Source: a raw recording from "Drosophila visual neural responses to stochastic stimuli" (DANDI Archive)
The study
The authors change ion channel expression in single cell types of the fly motion-detection circuit and image neurons while living flies view visual stimuli, to ask how the timing of excitatory and inhibitory inputs sets speed tuning. T4 (light edges) and T5 (dark edges) are direction-selective; T4 receives inhibition from Mi4 and the amacrine cell CT1.

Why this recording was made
It is one of many, across manipulated flies and genetic controls. This female carries RNAi against the calcium channel cacophony in CT1. T4 and T5 in the optic lobe express GCaMP6f (brighter when calcium rises; 930 nm excitation). Left: fluorescence, fixed contrast. Right: dF/F against each pixel's 25th percentile in this clip, black -33.5%, white +435.3%, dim pixels damped. The clip is raw frames 1-780 of 12762, four averaged per frame: 195 frames about 0.31 s apart, 0-59.69 s at the stated 13 Hz (the series header says 3 Hz, taken as an error). 1 px smoothing, enlarged 2x. Frames appear already motion-corrected, so black margins and jumps can occur; bleaching is uncorrected. Stripes or uniform flicker are probably stray stimulus light. The session included random gratings, but what was shown during this clip is not stored. Scale and orientation are not recorded; no structures are labelled. The clip was not chosen for its content and may be uneventful.

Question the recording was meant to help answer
How do T4 and T5 calcium signals respond to visual stimuli when cacophony is targeted in CT1, compared with controls? Within this clip: does fluorescence change, where and when?

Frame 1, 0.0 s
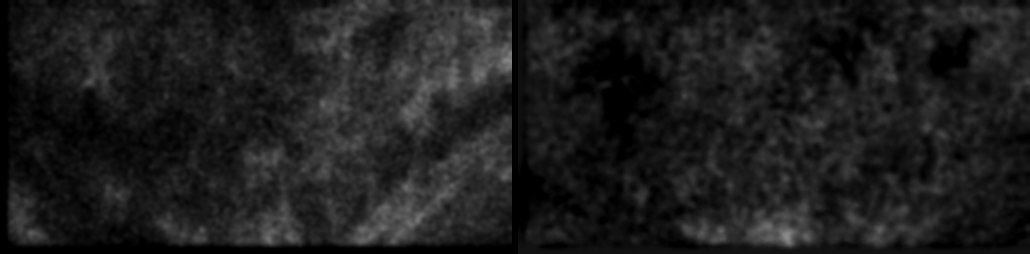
T4 and T5 neurons compute the direction of moving edges in the fly's optic lobe, and here their GCaMP6f reports calcium in a living female. From other work, T4 dendrites lie in medulla layer 10 and T5 dendrites in the lobula's outermost layer, while both send axons to the lobula plate, sorted into four layers by preferred direction. Each dendrite compares excitatory and inhibitory inputs arriving from neighbouring points in visual space with different delays. CT1, a single large amacrine cell, contributes inhibition column by column. Knocking down cacophony, the presynaptic calcium channel, should weaken CT1's release and so might change the strength or timing of that inhibition, and with it speed tuning.

At the start, most of the labelled arbor sits near its resting calcium level, with faint, grainy dF/F and no sharply responding column. Baseline GCaMP6f outlines dense neurite bands with a dark, sparsely labelled gap between them; these are probably T4/T5 neuropil layers, but which ones cannot be assigned. One patch at the neuropil's cropped lower border is moderately above baseline. It could be local T4/T5 activity, though tissue shifting at the crop edge, or stray stimulus light, could also raise it. One frame cannot show a response.

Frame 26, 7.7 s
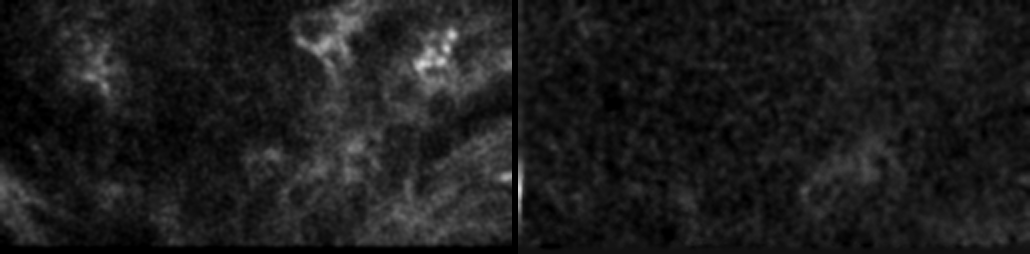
T4/T5 neurites in the middle of the neuropil and at the lower border probably carry a brief calcium rise as the recording starts, before one middle patch settles more slowly. At 0.3 s the border patch, faint in the opening frame, and fibres near the striated bundle brighten together. The sharp arbors come into view only by 0.6-0.9 s, so the first two frames sampled a displaced plane and part of this rise is refocusing. The border signal nevertheless declines gradually until about 2.5 s, after the plane has settled, as clearing calcium would.

The middle patch stays raised from 1.2 to 3.4 s and has roughly halved by 7.7 s, with a compact spot at one end still visible at 6.5 s. GCaMP6f normally decays faster than this, so a single brief burst fits poorly. Fading sustained drive, perhaps adaptation after light or scanning began, is more plausible. The branched arbor and the cluster of bright puncta dim much less, which argues against global light or bleaching, although a drift in depth could also dim one patch. With stimulus timing absent, this decline cannot be tied to weakened CT1 release.

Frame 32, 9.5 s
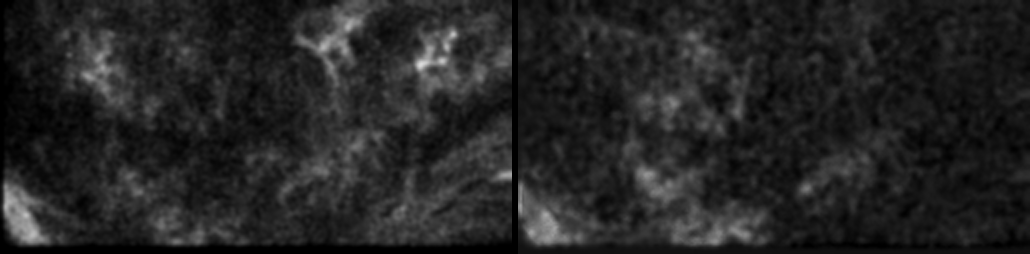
T4/T5 neurites on the side away from the bright branched arbor grow brighter together, probably because visual drive is raising their calcium. Weak signal appears near the lower border by 8.3-8.6 s. It strengthens there and in the corner neuropil by 8.9 s, then patches farther up join by 9.5 s. A stimulus reaching neighbouring columns in turn could recruit them in such an order, and GCaMP6f can easily follow a build-up over about a second.

The branched arbor, puncta and striated bundle keep their shapes and places over the same interval, which makes a tilt or depth shift the weaker explanation, although a thin process appearing among the brightening patches could be coming into focus. Stray light should not be this patchy. Several flies in other recordings of this study, including both control genotypes, also begin to respond at about this time after recording starts, as a shared stimulus sequence would cause.

The middle patch briefly strengthens again around 8.3-8.6 s without clearing, so the account of steadily adapting drive is now less secure.

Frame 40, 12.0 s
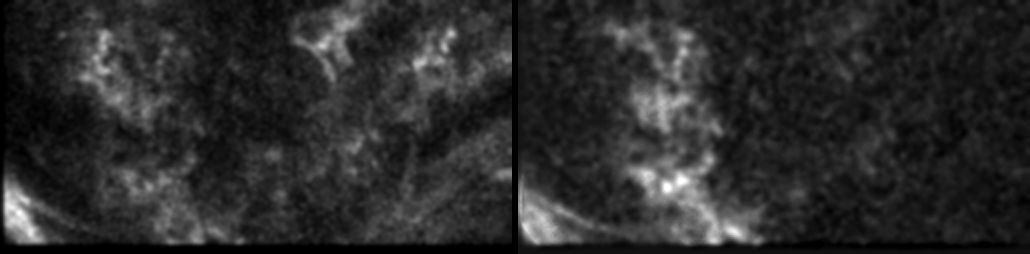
A strip of T4/T5 neurites beside the bright corner tissue probably receives a fresh, stronger calcium drive at the end of this interval. The broad rise at 9.5 s had already split: the neurites farthest from the corner fall back by 10.5 s, while the lower strip, the border and the corner tissue keep climbing together. Small spots nearer the arbor flash at 11.4 s. By 12.0 s much of the strip is elevated, roughly 150-220% above baseline, with puncta that could be axon terminals or dendritic varicosities. Such a rapid step suits GCaMP6f, and neighbouring columns driven together by a moving edge could produce it.

The corner tissue brightens in step with the lower strip rather than in jumps, so the two probably share a slow source, either sustained drive or gradual refocusing. The middle patch fades as the strip strengthens, which argues against uniform stray light. The branched arbor and puncta hold their shapes at 12.0 s, so tissue movement explains little of the step. Without stimulus timing, the rise cannot be attributed to altered CT1 inhibition.

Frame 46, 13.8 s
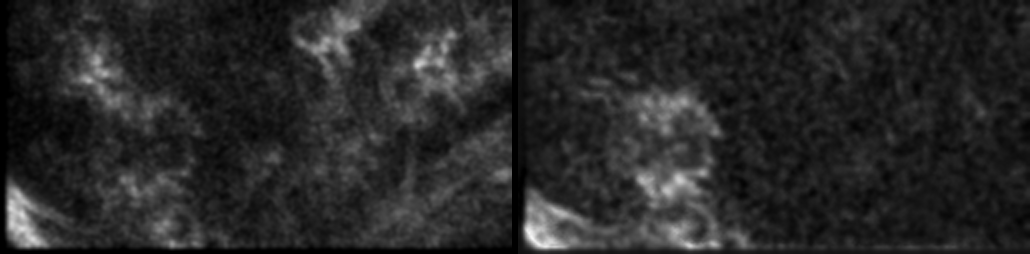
Calcium probably passes from one group of T4/T5 neurites to the next, as a moving edge would cause by driving neighbouring columns in turn. Beyond the far end of the strip from the corner tissue, the elevated patch at 12.0 s gives way at 12.3 s to neurites nearer the branched arbor. At 12.6 s, when this band peaks, still nearer neurites are active while the first ones have fallen back; at 12.9 s the signal has roughly halved but lies nearer the arbor again, and it is essentially gone by 13.2 s. Neurites at the lower border show a briefer spread in the same direction.

The branched arbor and puncta cluster keep their shapes and positions while this happens, so local calcium explains the sequence better than tissue movement, though a tilt in depth could contribute. The rest of the strip stays elevated and weakens only modestly, so the strip at 12.0 s contained both transient and sustained signals. The sustained part could reflect continuing local drive or a lasting shift in focal plane. Without the stimulus record or controls, neither direction preference nor CT1's effect can be read from this.

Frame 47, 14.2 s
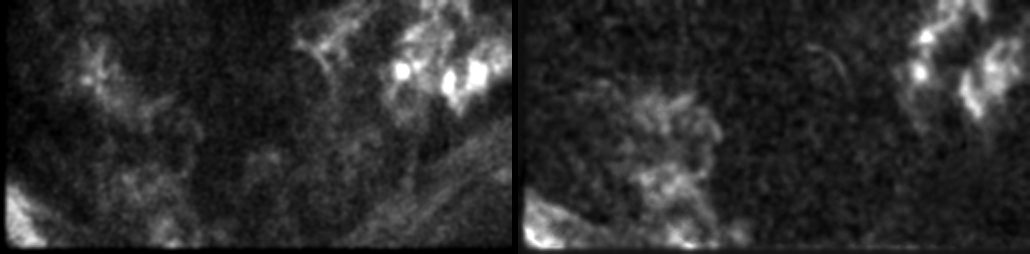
Neurites in and around the puncta cluster, quiet at 13.8 s, jump in GCaMP6f signal by 14.2 s, most likely because calcium surges there. Two compact spots, possibly boutons, and an elongated branch beside them rise steeply in dF/F, several neurites reaching more than twice their resting brightness. GCaMP6f can climb this much in about 0.3 s, and strong synchronous drive to a few T4/T5 terminals could produce such a patchy rise.

A depth shift is possible, because the brightest spots do not simply overlie the earlier puncta, but it is less likely. The neighbouring branched arbor keeps its shape, and the thin curved outline beside it in dF/F is no more than a small sideways or vertical shift would leave. The sustained strip on the opposite side weakens only modestly. Uniform stray light would not raise one cluster while other tissue dims. Whether the rise decays in place should test this reading. Nothing here isolates CT1's contribution.

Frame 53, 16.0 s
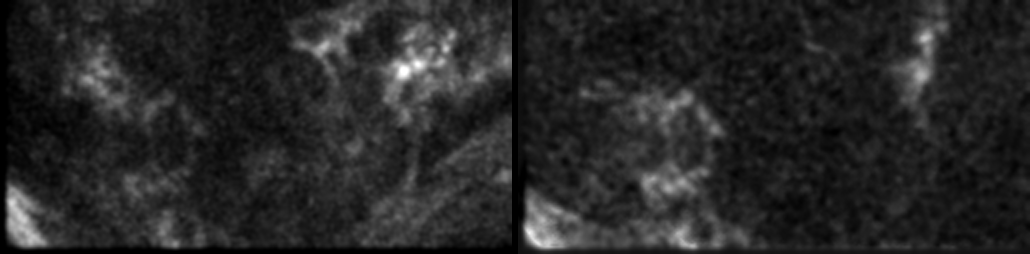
A strong calcium transient most likely ran through a small group of T4/T5 neurites here, rising within about 0.6 s and decaying over roughly 2 s. The puncta cluster and the branch beside it peak around 14.5-14.8 s, when a thin neurite running from the cluster into the striated bundle also brightens. The branch falls back first, to about a quarter of its peak by 15.4 s and near baseline by 16.0 s. The chain of puncta fades more slowly in place and still holds about 40% of its peak at 16.0 s.

The neurite is probably an axon or connecting fibre. Its calcium peaks about half a second after the puncta and has mostly gone by 16.0 s. This lag need not mean slow conduction, since electrical signals cross such distances in milliseconds; a smaller or slower calcium entry in the fibre would do.

The branched arbor keeps its shape throughout, and this graded decay at fixed positions supports calcium over a depth shift. The opposite strip stays elevated, so the transient is local. The different decay rates could reflect different inputs or cells, but nothing here shows whether CT1 contributes.

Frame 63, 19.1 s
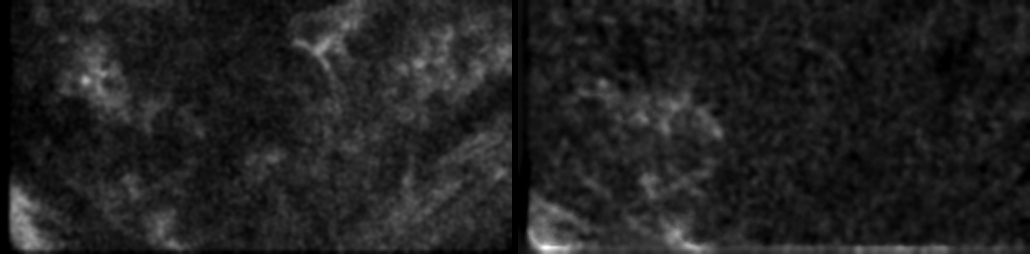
The puncta cluster's T4/T5 neurites finish clearing their calcium, while the neurites on the opposite side come down far more slowly. The chain of puncta is much weaker by 16.6 s and almost at baseline by 16.9 s, yet the cluster stays visible, its inner spots settling slightly dimmer than before the surge. This completes the in-place decay and further supports a real transient over a depth shift. A faint patch at the cluster's upper end at 17.5 s fades by 18.5 s; it could be a small second calcium event, but it is barely above the noise.

The lower part of the opposite strip about halves over this interval and the upper part falls by a quarter, too slowly for GCaMP6f alone after one burst. Waning sustained drive would fit, as would tissue slowly drifting out of plane. The strip keeps its place and declines smoothly through the small frame shift at 19.1 s, so that shift does not account for it; only the thin bright lower edge does follow the crop. The corner tissue dims in parallel with the strip, which suggests a shared cause. No effect of CT1 can be inferred.

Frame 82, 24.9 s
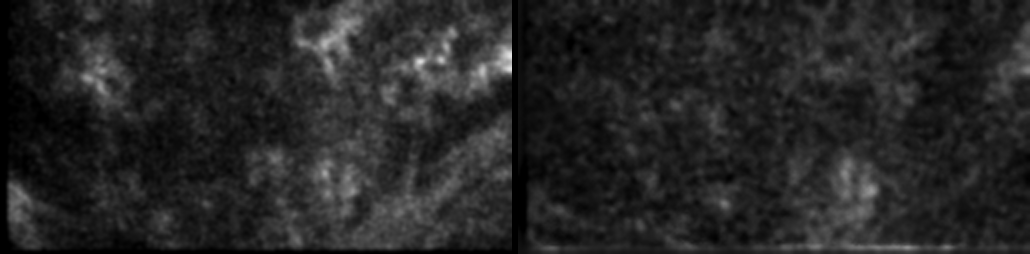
T4/T5 neurites at the lower border, between the branched arbor and the striated bundle, probably take up calcium from 24.3 s. A compact border patch appears first, together with the outer edge of the puncta cluster. At 24.6 s the border signal widens and extends upward, and by 24.9 s two compact foci stand out within a diffuse patch above the border as the lowest part fades. GCaMP6f can rise this fast, and a stimulus moving across neighbouring columns could shift activity upward in this way. Other flies of the study, controls included, also turn active at about 24 s, which favours shared visual drive.

From 20.0 to 24.0 s the opposite strip and the corner fade slowly, while the puncta cluster contains a spot below its baseline. The strip then loses about 40% of its remaining signal between 24.0 and 24.9 s, as the puncta regain brightness. These reversals could mean a local refocusing, but the arbor and bundle largely keep their form, so waning drive remains possible. CT1's role remains untested.

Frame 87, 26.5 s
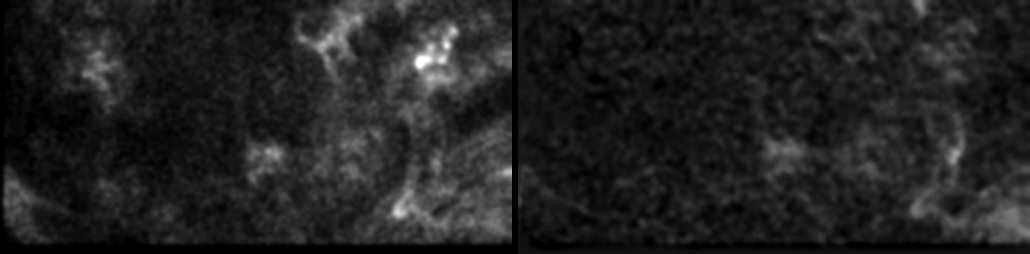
T4/T5 neurites between the branched arbor and the bundle probably carry a local calcium rise that also involves their neighbours. The patch from 24.9 s stays elevated as a compact patch farther from the bundle joins at 25.2 s and strengthens by 25.5 s. Both weaken by 26.2 s, after the first has briefly brightened again in its lower part at 25.8 s. Fading at roughly fixed positions favours calcium over a focal shift, and neighbouring columns driven slightly apart in time could give this order. The farther patch regains signal at 26.5 s, so this was not one clean decay.

Another change joins at 26.5 s. Thin, looping neurites and a bright foot appear beside the bundle while its straight striations give way to a different texture, which had begun by 26.2 s. Calcium rising in these particular processes would make them stand out, and the arbor and puncta nearby keep their shapes, so this is at least as likely as other processes entering the focal plane. CT1's contribution remains unknown.

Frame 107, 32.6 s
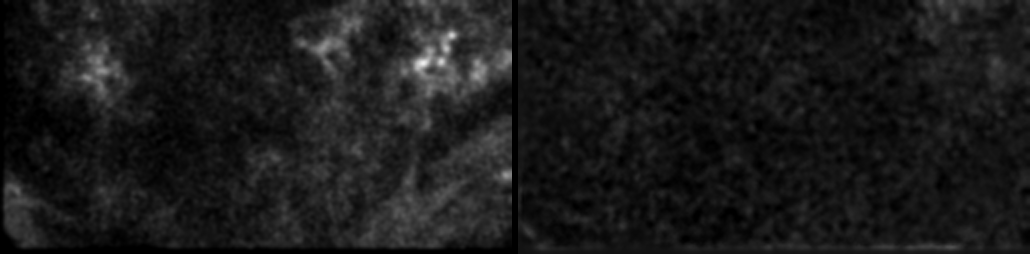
Calcium probably passes to yet another neighbouring group of T4/T5 neurites before the tissue returns to rest. The patch farther from the bundle peaks at 26.8 s, and the neurites just beyond it, on the side away from the bundle, peak at 27.1 s. By 28.6 s the first group is at baseline while the second is weaker but in the same place, and by 29.2 s it too is nearly gone. With the patches of 24.9-25.5 s, this makes a stepwise spread away from the bundle, as an edge crossing neighbouring columns could produce.

The chain along the puncta cluster also rises modestly, peaking around 27.1 s, and the looping neurites and the bundle beside them peak at 26.5-26.8 s. All of these fade over about 1.5 s, and straight striations return by 28.6 s. A graded decline shared by several structures fits clearing calcium better than a plane snapping back, though slight refocusing may add to it.

The tissue is quiet through 31.7 s, with the puncta still bright at rest. A weak rise beside them at 32.6 s could be calcium or renewed movement. Whether weakened CT1 release shaped the spread cannot be told.

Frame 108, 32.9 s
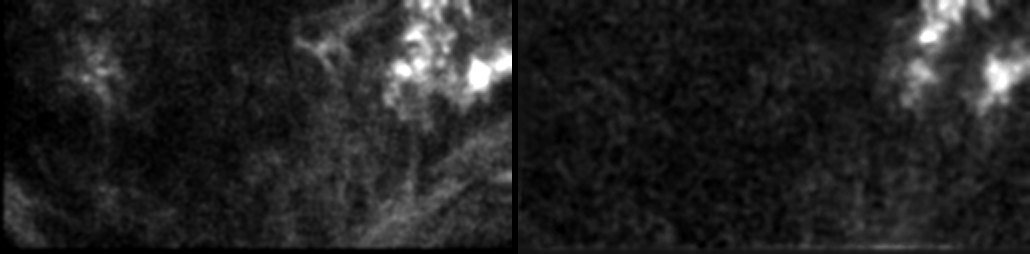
T4/T5 neurites in and beside the puncta cluster most likely fire a second strong calcium transient, similar in extent and strength to the onset at 14.2 s. The weak signal at 32.6 s now looks like its onset: the faint areas at the cluster's upper end and outer side are where GCaMP6f climbs steeply by 32.9 s. The active tissue forms two groups, a chain of spots on the side facing the branched arbor and a compact patch with short branches at the outer edge. The neurites between them change less, so the drive reaches some terminals or branches more than others. Shared input to a few neighbouring columns could do this.

The branched arbor keeps its shape as the cluster brightens, as it did at 14.2 s, which argues against a depth shift. In other recordings of the study, control flies included, T4/T5 activity also rises within about a second of this time. A shared stimulus sequence would explain that agreement. Decay in place would favour calcium further. CT1's part remains unknown.

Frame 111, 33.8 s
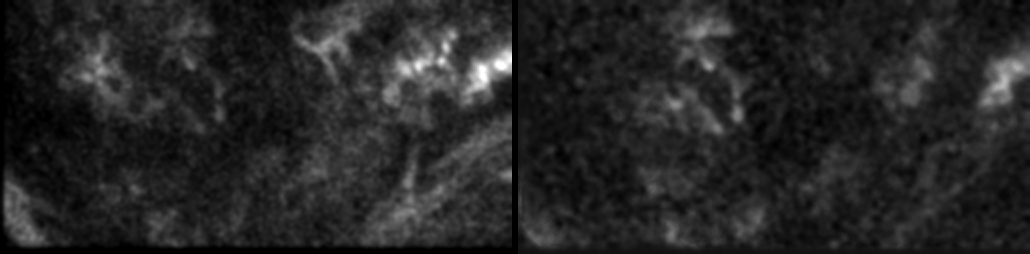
The T4/T5 neurites of the puncta cluster are clearing the strong calcium transient from 32.9 s, but not in step. The chain's upper spot falls first, to well under half by 33.5 s. Its lower spots brighten at 33.2 s, then fade, while the outer patch extends toward the bundle and is still elevated at 33.8 s. This order could mean that neighbouring columns were driven slightly apart in time, and the speed suits GCaMP6f. Graded fading at fixed positions, while the branched arbor hardly changes, favours calcium.

Several thin fibres running into the bundle brighten by 32.9 s and peak at 33.2 s, about as strongly as the single fibre did around 15.1 s. They are probably axons or connecting fibres of the active cells, now peaking almost together with the terminals.

On the opposite side, neurites faintly raised at 33.5 s become clear by 33.8 s, including a curved, beaded process. A second group is probably taking up calcium as the first recovers, although the process newly sharpens in fluorescence, so some entry into focus is possible. CT1's role remains unresolved.

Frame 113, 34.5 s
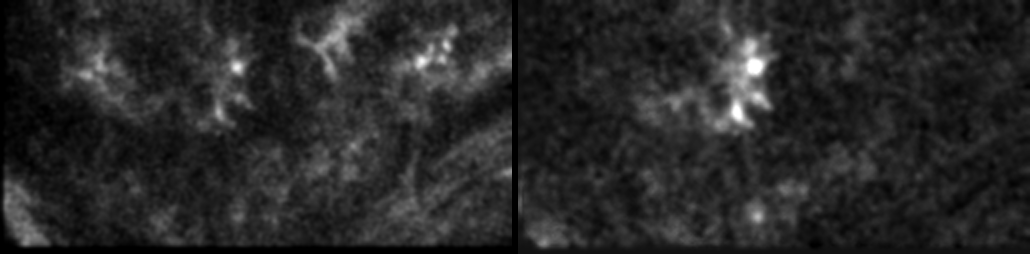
A second group of T4/T5 neurites, between the opposite-side tissue and the branched arbor, most likely takes up a strong calcium load while the puncta cluster finishes recovering. At 33.8 s the signal is modest in an upper patch and the curved, beaded process. By 34.2 s a compact spot beside that process, nearer the arbor, lights up, and by 34.5 s it is very bright, joined by two short branches lower down, one at about the beaded process's end, with diffuse signal between them. The upper patch has meanwhile faded, so activity shifts toward the arbor, as at 12.3-12.9 s. An edge crossing neighbouring columns could do this.

The arbor keeps its place and outline, only brightening somewhat, which makes calcium likelier than entry into focus, although the changed outline of the beaded process leaves some axial shift possible. The outer patch falls to near baseline within 0.7 s, fitting calcium clearance. CT1's contribution cannot be judged.

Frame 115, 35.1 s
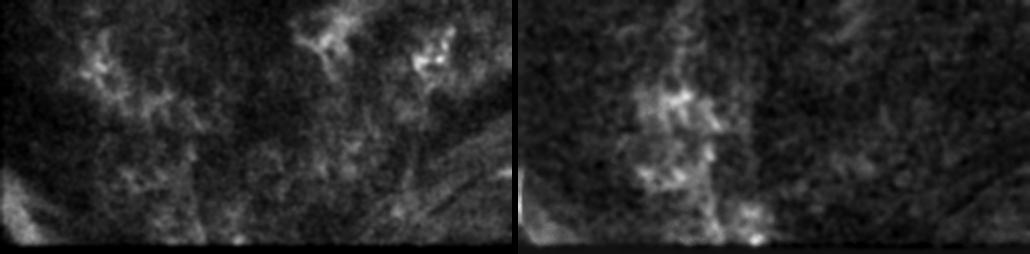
Activity in T4/T5 neurites now spreads away from the branched arbor, probably as calcium rises in neighbouring groups, while the group that peaked at 34.5 s collapses. By 34.8 s its brightest spot has lost more than half its signal, the lower branches remain as active as before, and the signal extends back toward the opposite-side tissue. A thin process also links these branches to a newly bright focus at the lower border. By 35.1 s the spot is almost at rest and activity lies farther from the arbor, in an upper patch, a lower one and a second thin process, while the border focus stays in place. The two processes could be fibres of neighbouring columns, active in turn.

This reverses the shift toward the arbor that I described at 34.5 s, so one edge moving steadily explains the whole sequence poorly. The spot fades no faster than the outer patch of the puncta cluster did at 15.1-15.4 s, so its speed gives no reason to invoke movement, though the tissue does shift slightly at 34.8 s. CT1's contribution cannot be separated.

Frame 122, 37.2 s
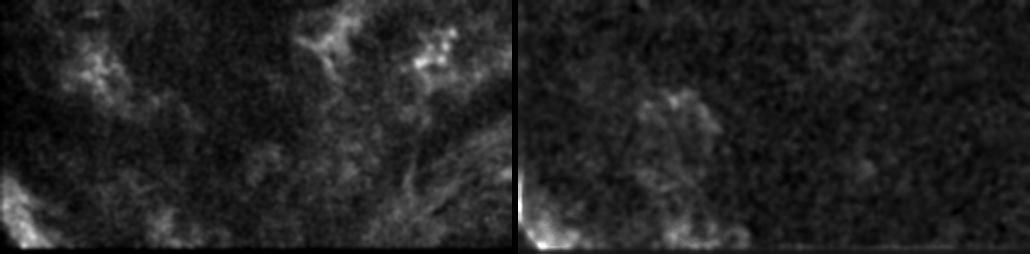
The T4/T5 neurites on the opposite side are clearing their calcium, and the spread away from the branched arbor goes no further. The upper and lower patches peak at 35.1-35.4 s, then fade together at fixed positions, to a little over half by 36.3 s and about 40% by 37.2 s, when the upper one keeps mainly an arc and a short oblique process. The graded decline supports calcium for much of the 35.1 s signal. It outlasts a single GCaMP6f decay, so drive probably tapered or neighbouring cells stopped at different times.

Between 35.1 and 35.4 s the corner tissue doubles in brightness and the neighbouring border brightens with it, as the border focus gives way to one nearer the corner and the thin process is lost. No frame displacement accompanies this step. The corner and border then fade alongside the patches, somewhat more slowly, so they may belong to the same spread of activity reaching its far end, although a change in depth cannot be excluded. The puncta cluster stays bright at rest without a matching response. CT1's influence on this recovery cannot be judged without controls.

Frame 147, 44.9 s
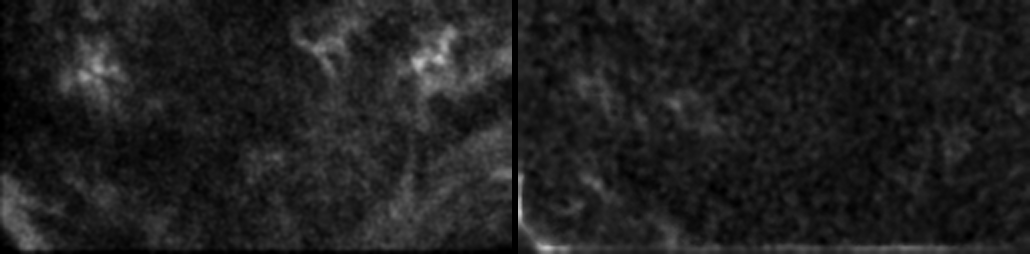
T4/T5 neurites are mostly back near resting calcium, with no transient like those at 14.2 or 32.9 s. The puncta cluster and branched arbor stay visible in fluorescence with little dF/F, so the labelled cells are still in view but apparently not strongly driven.

On the opposite side, the lower patch is nearly gone by about 41 s, but the upper arc lingers at a low level to 44.9 s. That is too long for GCaMP6f to be clearing one burst, so the arc probably reflects weak continuing drive or slowly refocusing neurites. A short oblique process near the corner appears by 41.2 s and stays weakly raised in place. The corner tissue dims gradually from its peak without shifting, to about a fifth of that level by 44.9 s, much as it did after the first episode. A faint elevation across the whole field accompanies this period, as it did around 16-22 s, and is probably stray light or a general rise in signal; it cannot explain the much stronger local remnants. This quiet period says nothing specific about CT1.

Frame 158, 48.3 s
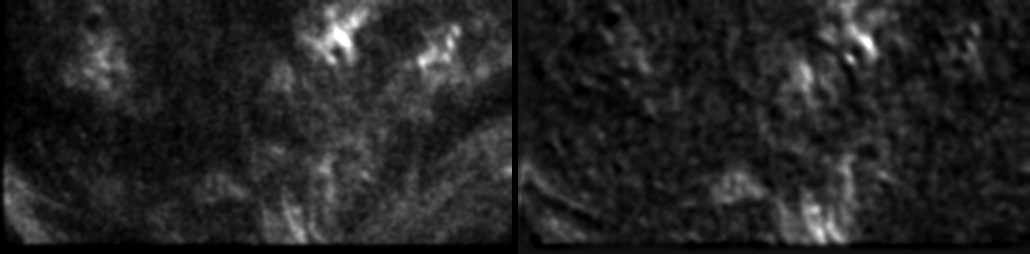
Several groups of T4/T5 neurites probably take up calcium in turn, ending the quiet period. The lingering arc on the opposite side has nearly faded by 46.2 s. At 46.8 s a compact focus brightens between that side and the branched arbor, roughly where activity peaked at 34.5 s. By 47.1-47.4 s it is weaker as neighbours farther from the arbor join, and by 47.7 s the group is clearing, fast but plausible for a brief GCaMP6f response.

The lower border begins to rise at 47.4 s, and at 47.7 s a broad patch there is strong while the arbor, until now little changed, brightens together with a small patch beside it. The puncta and bundle hold still, favouring calcium over displacement. Other flies of the study, controls included, are active at about this time too. Visual drive moving to other columns could explain the change, but the jump between distant groups fits one steadily moving edge poorly.

At 48.3 s the tissue shifts, outlining even the puncta and corner in dF/F. The arbor and border patch were already bright, so the shift sharpens outlines more than it creates the signal. CT1's role remains untested.

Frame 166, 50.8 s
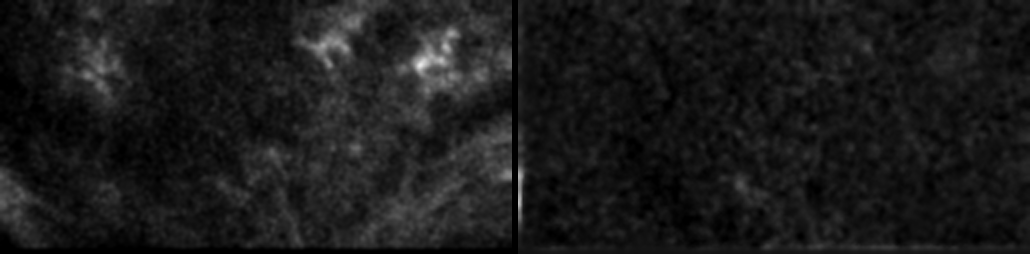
T4/T5 neurites between the branched arbor, the bundle and the lower border probably go through one more staggered calcium event, then clear quickly. The striated border patch weakens from 48.6 s, but the patch beside the arbor peaks then and stays strong until 49.5 s. A beaded chain between the border and the arbor, partly raised from 48.3 s, strengthens at 48.9 s. A group nearer the bundle peaks at 49.2 s and another on the opposite-side flank at 49.5 s, while the chain itself peaks last, at 49.8 s. With the chain rising first and peaking last, a single edge sweeping one way fits poorly; differently tuned cells or several stimulus features could explain it.

The puncta stay put, and their movement outlines have weakened while these groups brighten in raw fluorescence, favouring calcium. Almost everything is near baseline by 50.5-50.8 s, quick but possible for GCaMP6f. The arbor also looks different only while it and its neighbours are bright, and returns to its earlier form by 50.8 s, so local activity may account for much of that change. Without controls, this rapid recovery says nothing about CT1.

